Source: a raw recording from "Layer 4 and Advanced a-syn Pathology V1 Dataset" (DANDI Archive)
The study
Preformed fibrils (PFFs) of alpha-synuclein, which seed Lewy-like aggregates, were injected into mouse primary visual cortex (V1), and neuronal calcium was imaged there in living mice. Layer 4 was followed in Scnn1a-Cre:GCaMP8s mice 3-6 months after injection; Thy1-jRGECO1a mice were used for advanced pathology.

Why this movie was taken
It is one of many runs collected to follow activity after injection, and was not chosen for its content. It shows mouse 1160 (Scnn1a-Cre:GCaMP8s), 4 months after injection, in a spontaneous activity run; whether it received fibrils or was a control is not stated. GCaMP8s, mainly in layer 4 excitatory neurons, brightens when they fire; it does not label aggregates. Left: two-photon fluorescence, fixed contrast, gamma 0.8. Right: dF/F of the same field against each pixel's 30th percentile in the clip, black 0% to white +106%; fine speckle is noise and embossed edges are motion. Frames were rigidly aligned (shifts up to 4 px) and smoothed. Raw imaging was 10 Hz, four frames averaged into each of 150 (0.4 s apart), covering 0-59.6 s, an excerpt (raw frames 1993-2592 of 3000). Brief events are blurred. Scale is not recorded; the view may be rotated or mirrored.

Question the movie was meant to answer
What spontaneous calcium activity, if any, do the labelled V1 neurons show, and how is it distributed across cells and time?

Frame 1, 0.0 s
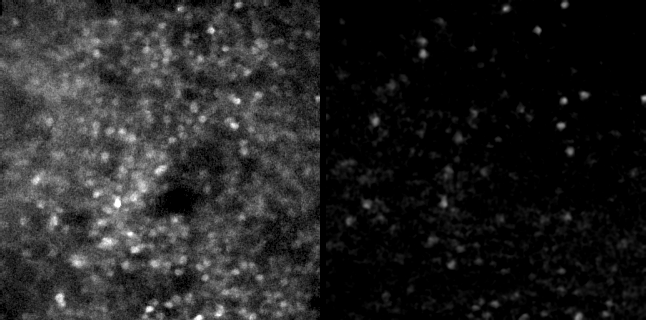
The labelled cells are mainly excitatory neurons of layer 4, the main thalamic input layer of primary visual cortex. They normally combine thalamic drive with recurrent excitation, while local inhibition limits how many fire together. When a neuron spikes, calcium enters through voltage-gated channels and GCaMP8s brightens, then fades as calcium is cleared, so each flash is a slower, smoothed report of firing. This run probes spontaneous activity. In general, synuclein aggregates can disturb synapses and excitability, but this mouse's treatment is unstated and aggregates are unlabelled, so activity here cannot be assigned to pathology.

At this moment the population is sparsely active. About a dozen compact, soma-sized spots stand clearly above their own baselines, including a loose cluster of four in the close-up, while most labelled neurons stay near baseline. Some bright somata in the fluorescence image show little dF/F, so their brightness probably reflects expression or resting calcium rather than current firing. The diffuse glow between somata probably comes from labelled dendrites and axons plus out-of-focus cells, and the dark gap near the centre is probably a blood vessel or its shadow. A single frame cannot show whether the active cells began firing together or are at different stages of decay.

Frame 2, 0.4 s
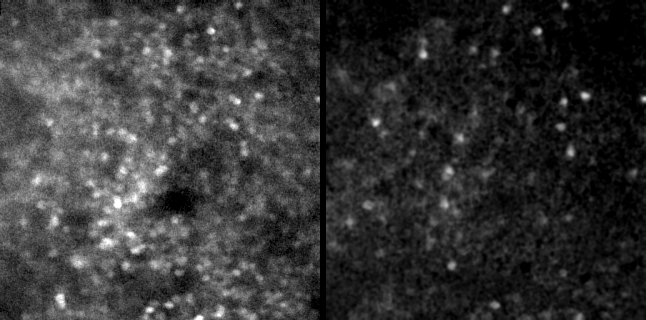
The same sparse set of layer 4 neurons stays active, and its members change by different amounts rather than rising or fading together. In the left-centre group, two somata brighten clearly above their surroundings, while a third gains little beyond the general rise around it. In the loose cluster of four on the opposite side, one cell strengthens clearly and another modestly, while the remaining two barely change; in the close pair farther up, one soma fades and its partner strengthens. Cells that gain signal have probably added spikes, while calcium is probably being cleared in those that dim. GCaMP8s signals from brief firing normally fall substantially within a few hundred milliseconds, so persistence here suggests continued or repeated spiking, although 0.4 s averaging blurs this.

The tissue between somata also brightens across the whole field, by about 15%, least toward the lower right. This neuropil signal pools calcium in many dendrites and axons, and in other V1 recordings it is shared over long distances (PMC5519560). Labelled cells keep their positions and sharpness, so a shared rise in input fits better than a change of focus, but it is not a burst of the somata themselves.

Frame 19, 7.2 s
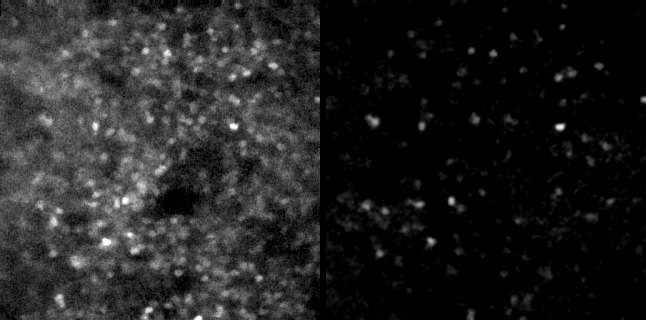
Layer 4 activity passes between small, changing groups of neurons rather than recruiting the whole population. Toward the upper right, one soma switches on by 0.8 s, is among the brightest to 2.8 s and then fades in steps, with neighbours joining from 1.2 to 2.4 s. One soma beside the vessel-like gap is bright by 1.6 s and stays prominent to 6.0 s, probably through repeated spiking, then weakens. A local group extending leftward from it brightens at 4.0 s and gains members at 4.8 s; most of it has faded by 6.0 s. Shared thalamic or recurrent input could align such neighbours, with inhibition and falling drive ending the episode, but the cells' row-like arrangement means within-frame motion may contribute. A neuron above and to the right of the gap becomes the strongest by 6.8 s.

By 7.2 s the signal between somata has dropped across the field, though scattered somata remain elevated. The same cells stay in view with nearly unchanged contrast, and the gap only looks broader because the tissue around it is dimmer. Less calcium in dendrites and axons, as when shared input falls, therefore fits better than a focal shift, though a small axial movement cannot be excluded. Firing continues in some cells, so this is not network silencing.

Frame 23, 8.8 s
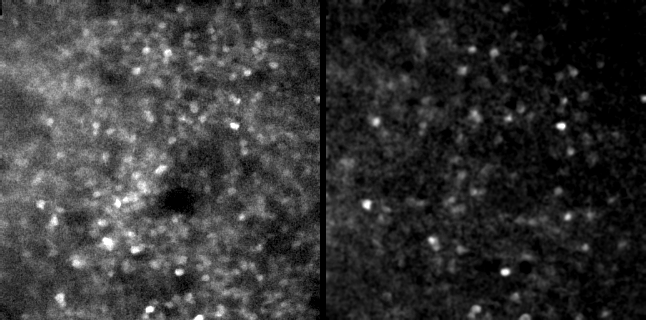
Individual layer 4 neurons keep firing on their own schedules. One soma below the vessel-like gap, unremarkable at 7.6 s, jumps to one of the strongest signals by 8.0 s and is still bright at 8.8 s. A rise within one 0.4 s sample fits a burst of spikes, and its persistence suggests that firing probably continued. A soma at the far left instead climbs in steps from 7.6 to 8.8 s, roughly doubling against its surroundings, as if calcium were building up over repeated spikes. One neuron above and to the right of the gap stays bright throughout, while the previously prominent soma beside the gap fades, probably as its calcium is cleared.

The signal between somata reaches its low at 7.6 s, about a quarter below its level at 6.8 s, begins returning at the lower right at 8.0 s, and is widespread by 8.4 s, though weak at the upper right. The cells stay the same and equally sharp through this dip. A spreading return of input to dendrites and axons is therefore more likely than a reversing focal shift, and the soma below the gap fires just as it begins.

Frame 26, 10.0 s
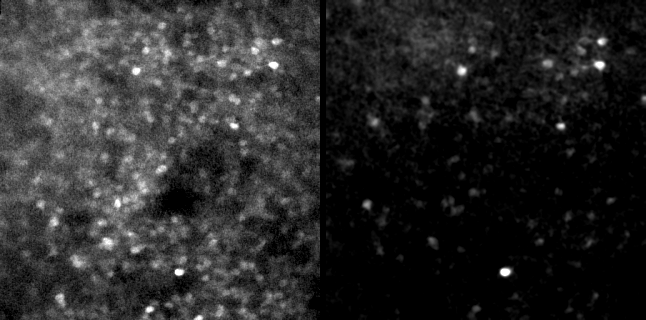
Layer 4 firing recruits another neuron and brings back earlier ones. One soma in the upper centre, modest at 9.2 s, jumps by 9.6 s and stays bright at 10.0 s. Toward the upper right, two nearby somata rise slightly at 9.6 s and strongly at 10.0 s, with weaker neighbours joining; both were active there in the first seconds, so the same local group is being engaged again. Shared thalamic or recurrent input could have recruited it, though their coincidence alone cannot show that the cells are connected. The soma below the vessel-like gap strengthens further, which fits continued spiking. The far-left soma holds to 9.6 s, then fades, probably through calcium clearance.

By 10.0 s the signal between somata has fallen across the lower field but risen toward the top, grading smoothly from one to the other. Cells keep their positions and sharpness across this change. A regional difference in dendritic and axonal input could produce it, while tissue movement is not evident. The upper group's somata rise far more than the tissue around them, so their activation does not depend on it.

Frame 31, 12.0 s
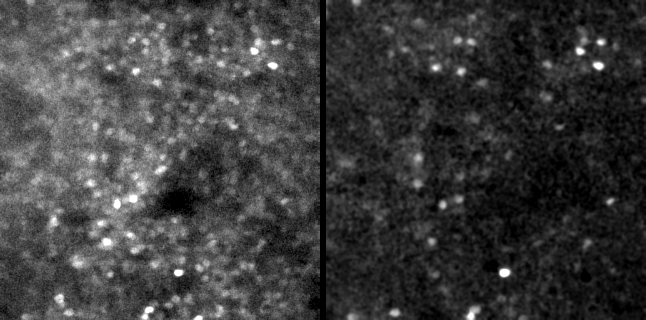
Layer 4 activity continues as staggered recruitment of single neurons. Left of the vessel-like gap, one soma brightens at 10.4 s, a second above it by 11.2 s, a third higher still at 11.6 s, and the first cell's close neighbour strengthens by 12.0 s. Successive onsets could reflect a slowly varying shared drive or local recurrent excitation, but independent firing would look similar at this sampling. In the upper centre, the earlier bright soma weakens while a neighbour rises to prominence by 11.6 s.

The upper-right pair stays active and a third soma joins strongly by 10.8 s. The group barely changes when the signal between somata returns across the lower field at 10.8 s, so its firing does not simply follow that shared signal. The soma below the gap has now stayed bright for about 4 s, far longer than a brief GCaMP8s transient normally lasts, so it is probably firing repeatedly. The soma above and right of the gap fades, as expected when firing slows and calcium is cleared. Several somata at the lower edge brighten together with the surrounding tissue from 10.4 to 11.2 s but clearly exceed it, so renewed firing that tracks shared input is likely.

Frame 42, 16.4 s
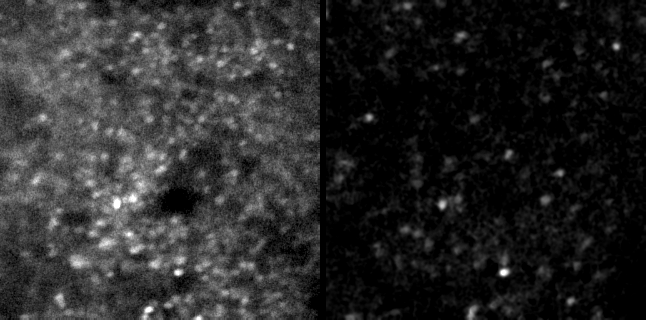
Layer 4 activity turns over cell by cell while a few neurons sustain theirs. In the upper-right group, a fourth soma is evident by 12.8 s and strengthens as the earlier three fade through 13.6-14.8 s. It stays bright to 15.6 s, then weakens. A handover like this fits shifting recurrent drive and inhibition, but independent firing remains possible. The upper-centre cells dim gradually from 12.8 s, as expected when firing slows and calcium is cleared. Left of the gap, one soma is bright from 12.8 to 15.6 s, and the soma below the gap has now stayed bright for over 8 s, so both probably keep firing.

At the far left, a patch broader than one soma builds to 14.8 s, then fades, perhaps from local dendrites or several defocused cells.

By 16.4 s the signal between somata has fallen across the field from its high at 15.2 s, and several somata dim with it. The cells stay sharp and in place, so dendrites, axons and somata are probably losing shared drive together. One left-side soma rises against this trend from 15.6 s and stands out by 16.0 s, so new firing is likely.

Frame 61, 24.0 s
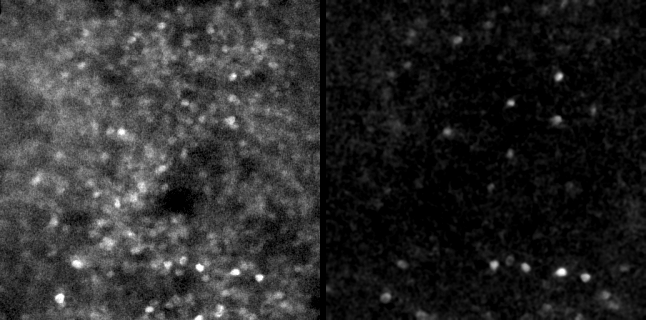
Layer 4 activity passes from one long-active neuron to others along the lower field, through a deep quiet period. The soma below the vessel-like gap weakens by 17.6 s and is nearly lost by 20.0 s, so its prolonged firing has probably slowed enough for calcium to be cleared. A soma farther right is bright by 17.6 s, peaks near 18.4 s, dims by 20.0 s and brightens again at 21.6 s, which suggests renewed spiking. Neighbours in its row then emerge: four somata are clear at 22.8 s, and by 24.0 s another member has surged past it. Shared input may engage them, but their unequal timing argues against one synchronous burst.

Toward the upper right, one soma fades by 20.0 s and returns by 22.8 s. Just below it, a soma bright from 17.6 to 18.8 s gives way at 19.6-20.8 s to the adjoining cell that was active there until about 11 s.

The signal between somata falls by about a quarter from 20.0 to 20.8 s and stays low to 22.4 s, when few somata stand out anywhere. Slight blurring marks movement at 19.2-19.6 s, but cells are sharp and in place during the quiet period. A shared fall in dendritic, axonal and somatic activity is therefore likely, from which the lower row and upper-right cells recover first.

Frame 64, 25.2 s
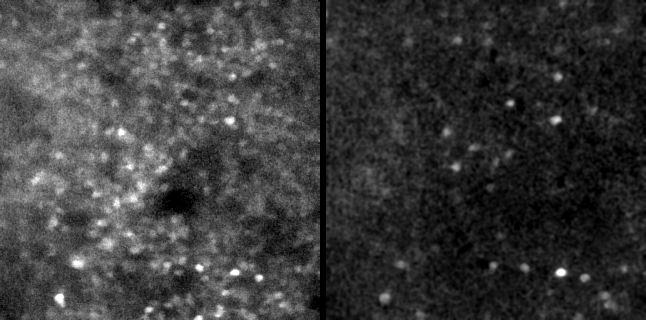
Layer 4 firing narrows to one dominant neuron in the lower row while another switches on up and to the left of the vessel-like gap. The row's brightest soma stays strong to 25.2 s, well beyond a brief GCaMP8s transient, so it is probably still spiking. Its neighbours fade progressively, even as the signal between somata rises at the end, which fits slower firing and calcium clearance. Their divergence again argues against one shared burst.

The newly active soma is not evident at 24.4 s, appears at 24.8 s while the surrounding signal is still low, and strengthens by 25.2 s, so new spiking is likely. Toward the upper right, one soma weakens while the one below it brightens.

The signal between somata dips at 24.4 s and rises across most of the field at 25.2 s while cells keep their positions and contrast, so a rise in dendritic and axonal calcium is the likelier source. A few faint spots emerge near the new soma at the same time; they may be cells beginning to respond to the same input.

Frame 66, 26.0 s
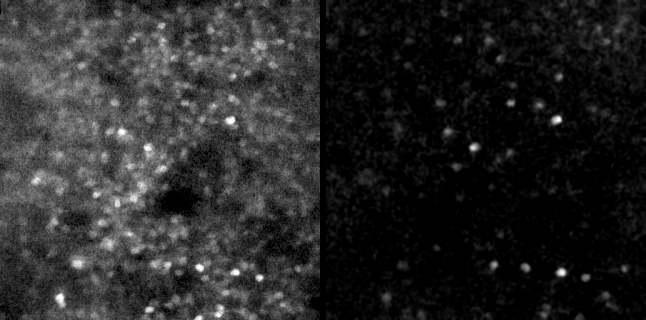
Another layer 4 neuron joins above and to the left of the vessel-like gap. One of the faint spots seen there at 25.2 s strengthens slightly at 25.6 s, then becomes one of the brightest somata by 26.0 s. It brightens while the surrounding signal falls, so added spikes are likely, whereas a nearby soma down and to its left fades, probably through calcium clearance. Neighbours again diverge, which fits selective recruitment better than a shared burst.

Toward the upper right, the lower soma stays strong while the one above it dims further; a weaker cell beside the strong one appears only at 26.0 s. In the lower row, the dominant soma probably keeps firing, and two cells to its left recover modestly, so their earlier fading was not the end of their activity.

The signal between somata drops in two steps, by about a tenth, most completely in the lower field. Cells stay sharp and in place, so this again fits a brief fall in shared dendritic and axonal input, which the strongest somata outlast.

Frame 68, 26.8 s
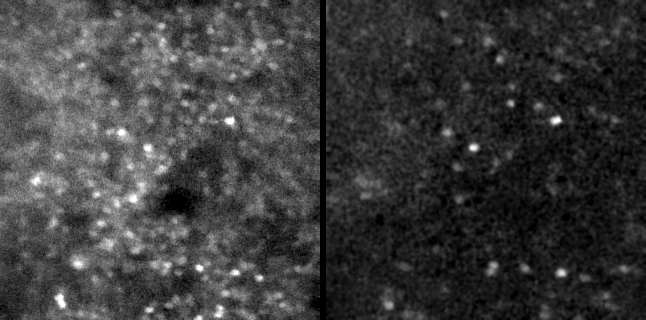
The same few layer 4 neurons carry most of the activity, with little new recruitment. The soma up and to the left of the vessel-like gap, the upper-right soma and the dominant lower-row soma all stay bright through 26.8 s. For the first, this follows its jump at 26.0 s, so further spiking is more likely than the decay of one brief burst. Other cells dim as the signal between somata rises, including the lower-row cell just right of the dominant one and the soma above the upper-right cell. This fits slower firing and calcium clearance.

In the lower row, the leftmost active spot extends downward, perhaps as an adjoining cell joins in. A lower-left soma rises well above its surroundings, so it has probably begun to fire, and the broad far-left patch strengthens too. The signal between somata recovers in two steps across nearly the whole field while the brightest somata barely change. Cells stay equally sharp, so shared input to dendrites and axons is probably returning without recruiting the population into a burst.

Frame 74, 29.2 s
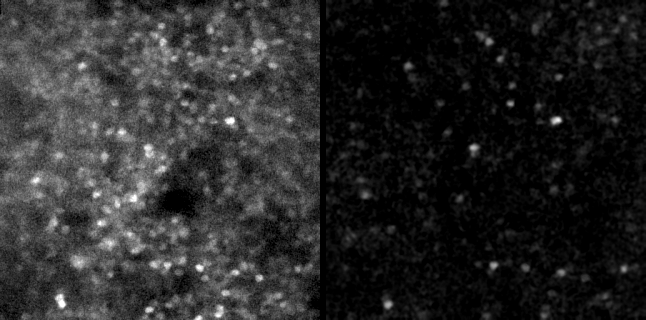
Layer 4 firing shifts again as two neurons switch on and the dominant lower-row cell winds down. The lower-left soma that was rising at 26.8 s dims slightly at 27.2 s, then jumps by 27.6 s. It stays bright at 28.0 s and remains above baseline at 29.2 s, despite low surrounding signal, so a burst followed by slower firing or calcium clearance is likely. Far above it, another soma emerges at 28.4 s, strengthens by 28.8 s and survives the background fall at 29.2 s, which supports new spiking.

The dominant lower-row soma fades from 27.6 s, while a cell at the row's right end becomes clearer from 28.4 s, again showing staggered activity. The upper-right soma dips at 28.0 s and recovers, probably with renewed spikes, whereas the soma up and to the left of the gap declines only slowly. The signal between somata falls, partly returns and falls again while cells stay sharp and in place. Input to dendrites and axons is probably fluctuating over a second or so without imposing common timing on these bright somata.

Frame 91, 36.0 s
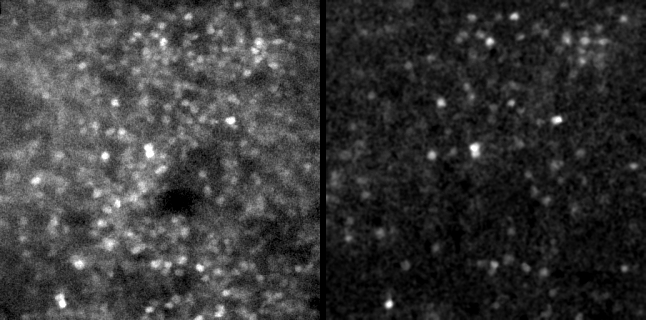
Layer 4 activity renews in a few previously active neurons, then recruits others elsewhere. The soma up and to the left of the vessel-like gap dims further by 30.4 s, then brightens by 31.6 s together with a lobe just below it, probably an adjoining cell. Both stay bright to 36.0 s, through small dips in the signal between somata, which fits renewed, repeated spiking. Shared input or a synaptic connection could couple them, but signal spill between touching cells could mimic this. An upper-centre soma, already moderately active, also brightens by 31.6 s and persists.

Toward the far upper right, a diffuse glow at 31.6-32.8 s resolves into several distinct somata by 33.6 s, which go on strengthening to about 34.4 s. Image sharpness does not change, so gradual local recruitment is likely, with the early glow perhaps reflecting their dendrites and axons. At least one of these cells was active at 10-13 s, so this patch is being engaged again. A soma left of the gap stands out by 34.8 s, another above it strengthens by 36.0 s, and the lower-left soma recovers gradually, suggesting renewed firing. The lower row's former dominant cell falls silent while others in the row persist, and the upper-right soma stays active throughout.

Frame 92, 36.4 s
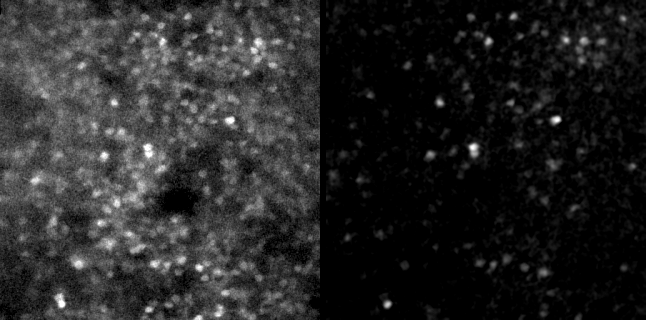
The same layer 4 neurons stay active, with no clear new recruitment. The touching pair up and to the left of the vessel-like gap and the upper-right soma remain bright, so their firing has probably continued. The pair now separates more clearly into two bodies, which supports two adjoining neurons rather than one cell, though it does not show that they are connected. The far upper-right group also persists. The two somata left of the gap, the upper-centre cell and the lower-left cell dim modestly, perhaps as firing slows and calcium is cleared.

The signal between somata falls by about a tenth within 0.4 s, most at the left and least toward the right. Cells keep their contrast and sharpness, so quieter dendrites and axons explain this better than a focal shift. The brightest somata continue through it, so their drive does not simply follow the shared input.

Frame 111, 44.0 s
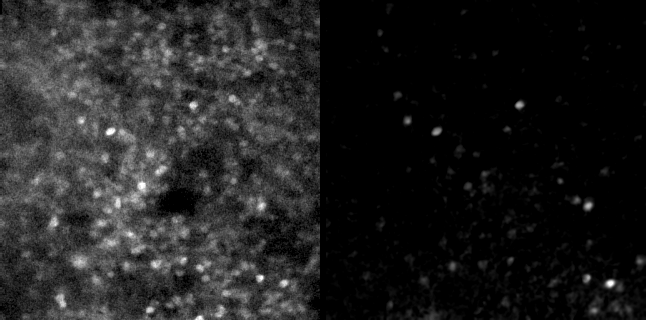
Layer 4 activity hands over almost completely to a new set of neurons. The touching pair up and to the left of the vessel-like gap stays bright to 37.6 s, then fades to near baseline by 40.0 s. The upper-right soma and lower-left cell also fade, probably as firing slows and calcium is cleared. Two neighbouring somata right of the gap emerge by 40.0 s and brighten by 41.6 s, while two more near the lower-right corner strengthen, one becoming dominant. That corner cell stays strong to 44.0 s, probably through repeated spiking, whereas the pair right of the gap dims. Shared input could have recruited these groups, but their differing time courses give no sign of one network burst. Higher up, one soma above the gap and another to its left appear by 41.6 s and persist, with two further left joining by 44.0 s.

The signal between somata surges at 37.6 s, most in the lower field, as horizontally stretched cells show tissue movement. It then falls steeply by 38.8 s and stays low to 44.0 s, deepest at 42.0 s, with the cells sharp and in their usual places. The movement may mark a change in the animal's behaviour or arousal, after which shared input to this patch is probably lower and only a few cells fire.

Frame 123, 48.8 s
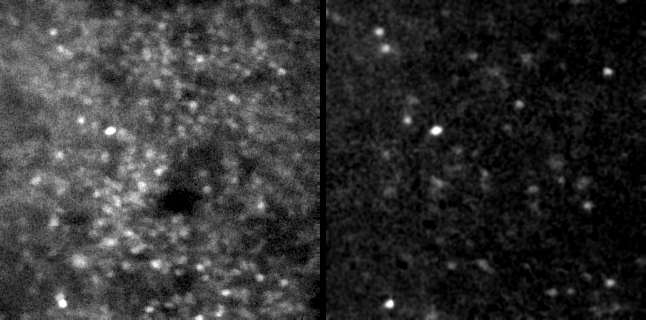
Layer 4 activity moves from the right and lower-right neurons to cells on the left and at the upper right. The pair right of the vessel-like gap, which was dimming by 44.0 s, brightens again by 44.8 s and is strongest near 45.6 s, so both cells probably resumed spiking. The pair then fades, and the dominant corner soma dims markedly by 48.8 s, even as the signal between somata rises. This fits slower firing and calcium clearance better than a general signal loss.

One upper-left soma is evident at 44.8 s and persists through low background; its neighbour joins by 47.2 s. Up and left of the gap, another soma dips, recovers by 47.2 s and surges by 48.8 s, probably with a new burst. A lower-left soma and an upper-right soma also strengthen from 48.0 s. Such spread-out, staggered onsets give no sign of one local burst. Weak shared drive remains possible, and the rising background may inflate the late gains, but these somata far exceed it.

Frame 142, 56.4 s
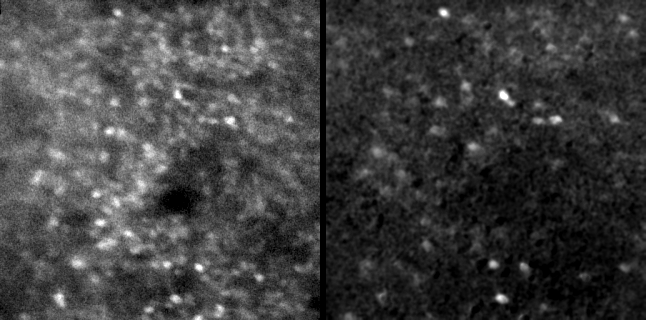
Layer 4 activity moves away from the left and far-right neurons and builds mainly above the vessel-like gap, partly by re-using earlier cells. By 50.0 s the upper-left pair has faded strongly and the somata up and left of the gap, at the lower left and at the upper right have dimmed. The surrounding signal drops only slightly and cells stay sharp, so slower firing and calcium clearance are the likely causes.

Two adjoining somata above the gap appear by 51.2 s. The upper one dims by 54.0 s while its partner holds, then surges by 55.6 s, so they probably spike separately despite touching. At the gap's upper-left rim, the upper cell of the touching pair that fired at 31.6-37.6 s returns by 52.8 s and peaks near 54.8 s; its partner rises much less, so the two are not firmly coupled. The upper-right soma active from about 24 to 37 s also returns from 54.0 s, and by 56.4 s a second body is distinct at its left. A top-edge soma stays bright from 51.2 s, suggesting repeated firing.

In the lower row, one neuron brightens by 50.0 s, dims, then recovers, probably with new spikes. The signal between somata rises in the upper field late on, perhaps with added shared input.

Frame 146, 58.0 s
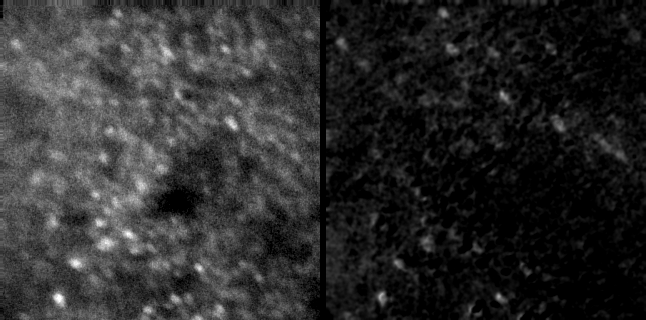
Layer 4 activity stays confined to scattered neurons, with a brief shift toward the lower left before tissue movement obscures it. Above the vessel-like gap, the upper cell of the adjoining pair stays bright to 57.2 s and dims by 57.6 s, probably as firing slows and calcium is cleared. To its right, a second body appears against the lower side of the bright soma at 57.2 s and persists at 57.6 s, while the neighbour on the left fades, perhaps a local turnover in firing. The lower-left soma jumps at 57.2 s, and three somata below and left of the gap become clearer. New spiking is possible, but their shared onset with an image shift makes better focus a serious alternative.

By 58.0 s nearly all somatic and surrounding signals drop, and cells are stretched along one diagonal. This points to movement rather than network silencing, and the oblique streak at the right is probably smeared somata, not an active neurite.

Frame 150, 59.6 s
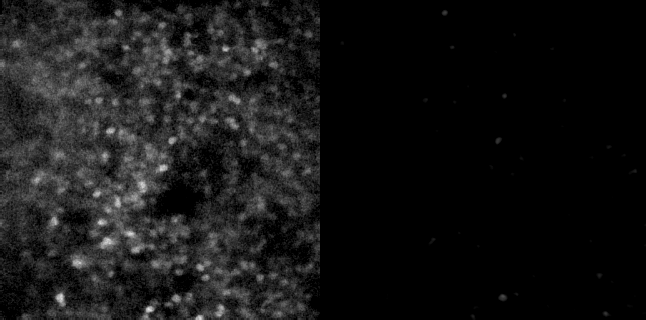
Layer 4 activity ends the excerpt as a few scattered signals, with no sign of a network burst. As movement eases at 58.4 s, about 20 somata become distinct almost everywhere at once, so restored sharpness explains this better than synchronous firing. The oblique streak at the right resolves into a compact soma, supporting my smear reading.

Most of these signals then shrink together, including those of the lower-left soma and its neighbours below and left of the vessel-like gap. The light between somata falls by about a quarter from 58.0 to 59.2 s, to the lowest level of the excerpt, while cells stay sharp and in their usual places and lose much less contrast. As after the movement near 38 s, a shared fall in dendritic and axonal activity is therefore likely, with fewer cells firing, although a small signal loss may add to it. Because that drop can push active cells below their baselines, near-darkness does not prove silence. The top-edge soma and one lower-row soma still exceed baseline at 59.6 s, probably through continued spiking. A soma at the gap's upper-left rim fades by 59.2 s and recovers slightly, too weakly to establish new firing.

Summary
Layer 4 excitatory neurons combine thalamic and recurrent excitation, while inhibition limits how many fire together. Spikes admit calcium, and GCaMP8s reports it as a brightening that fades as calcium is cleared. Throughout, sparse and changing sets of somata brightened while most stayed near baseline. About a dozen were active at 0.0 s. One neuron below the vessel-like gap stayed bright from 8.0 s past 16 s, probably through repeated spiking, while an upper-right group, first active in the opening seconds, fired again and turned over from 10.0 to 16.4 s. A lower row was active by 22.8 s and narrowed towards one dominant cell by 25.2 s. A touching pair up and left of the gap was bright from 31.6 to 37.6 s. By 44.0 s a largely different set was active, including a lower-right neuron, and from 51.2 s activity built above the gap, partly in cells that had fired before.

The neuropil signal between somata also rose and fell across the field, with deep lows at 7.6 s, 20.8-22.4 s, 38.8 to about 46 s and 59.2-59.6 s. Cells stayed sharp and in place through these lows, so shared changes in dendritic and axonal activity are likelier than focal shifts. Clear movement was brief, chiefly near 19.6, 37.6-38.0 and 58.0 s.

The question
The labelled neurons show spontaneous somatic calcium activity that is sparse, spread across the field and staggered in time. The frames at 12.0, 26.0 and 44.0 s show strong signals in largely different cells, yet several cells return after pauses of several to tens of seconds. On top of this runs a slower, field-wide waxing and waning: about twice as many somata stand above their own surroundings when the neuropil signal is high as when it is low (roughly 21 against 11 of 188 sites). Neighbours sometimes become active within seconds of each other, but their time courses diverge, and I saw no convincing population-wide burst. Spike counts, exact synchrony and the true active fraction remain unresolved because of 0.4 s averaging, possible small axial movement and a baseline taken within the clip. The near-dark 59.6 s frame is not evidence of silence. In other work, fibril-seeded mice had more spontaneous activity and synchrony in layer 2/3 of somatosensory cortex (PMC8643497), but with treatment unstated here, nothing can be attributed to fibrils.

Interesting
1. Neuropil and the number of active somata rose and fell together. A shared drive such as arousal or thalamic input could do this; a change in light collection or a slight axial movement could mimic part of it. My confidence that it is neural is moderate. Record pupil, running and a calcium-insensitive co-label together.

2. Single neurons stayed bright for many seconds, notably the one below the gap (8.0 to beyond 16 s). This could mean sustained firing or slow calcium clearance. I am confident of the duration, not the cause. Fast imaging with simultaneous cell-attached recording would separate them.

3. Neighbours were active in overlapping periods: the upper-right group (12.0 s), the lower row (26.0 s) and the touching pair (31.6-37.6 s). Shared input or local connections could explain this, but so could chance or signal spill. When the pair's upper cell fired again near 54 s its partner rose much less, which argues against tight coupling. My confidence is low to moderate. Test motion-corrected correlations against distance and shuffled data over many runs, then stimulate single cells optically.

4. Some somata, such as those at the lower left, look bright in fluorescence across widely separated frames while often showing little dF/F. High expression is likely, but raised resting calcium or steady firing is possible, since the baseline hides constant activity. My confidence in the cause is low. Compare a calcium-insensitive co-label or lifetime-based calcium imaging, then relate the cells to aggregates by post-mortem staining.

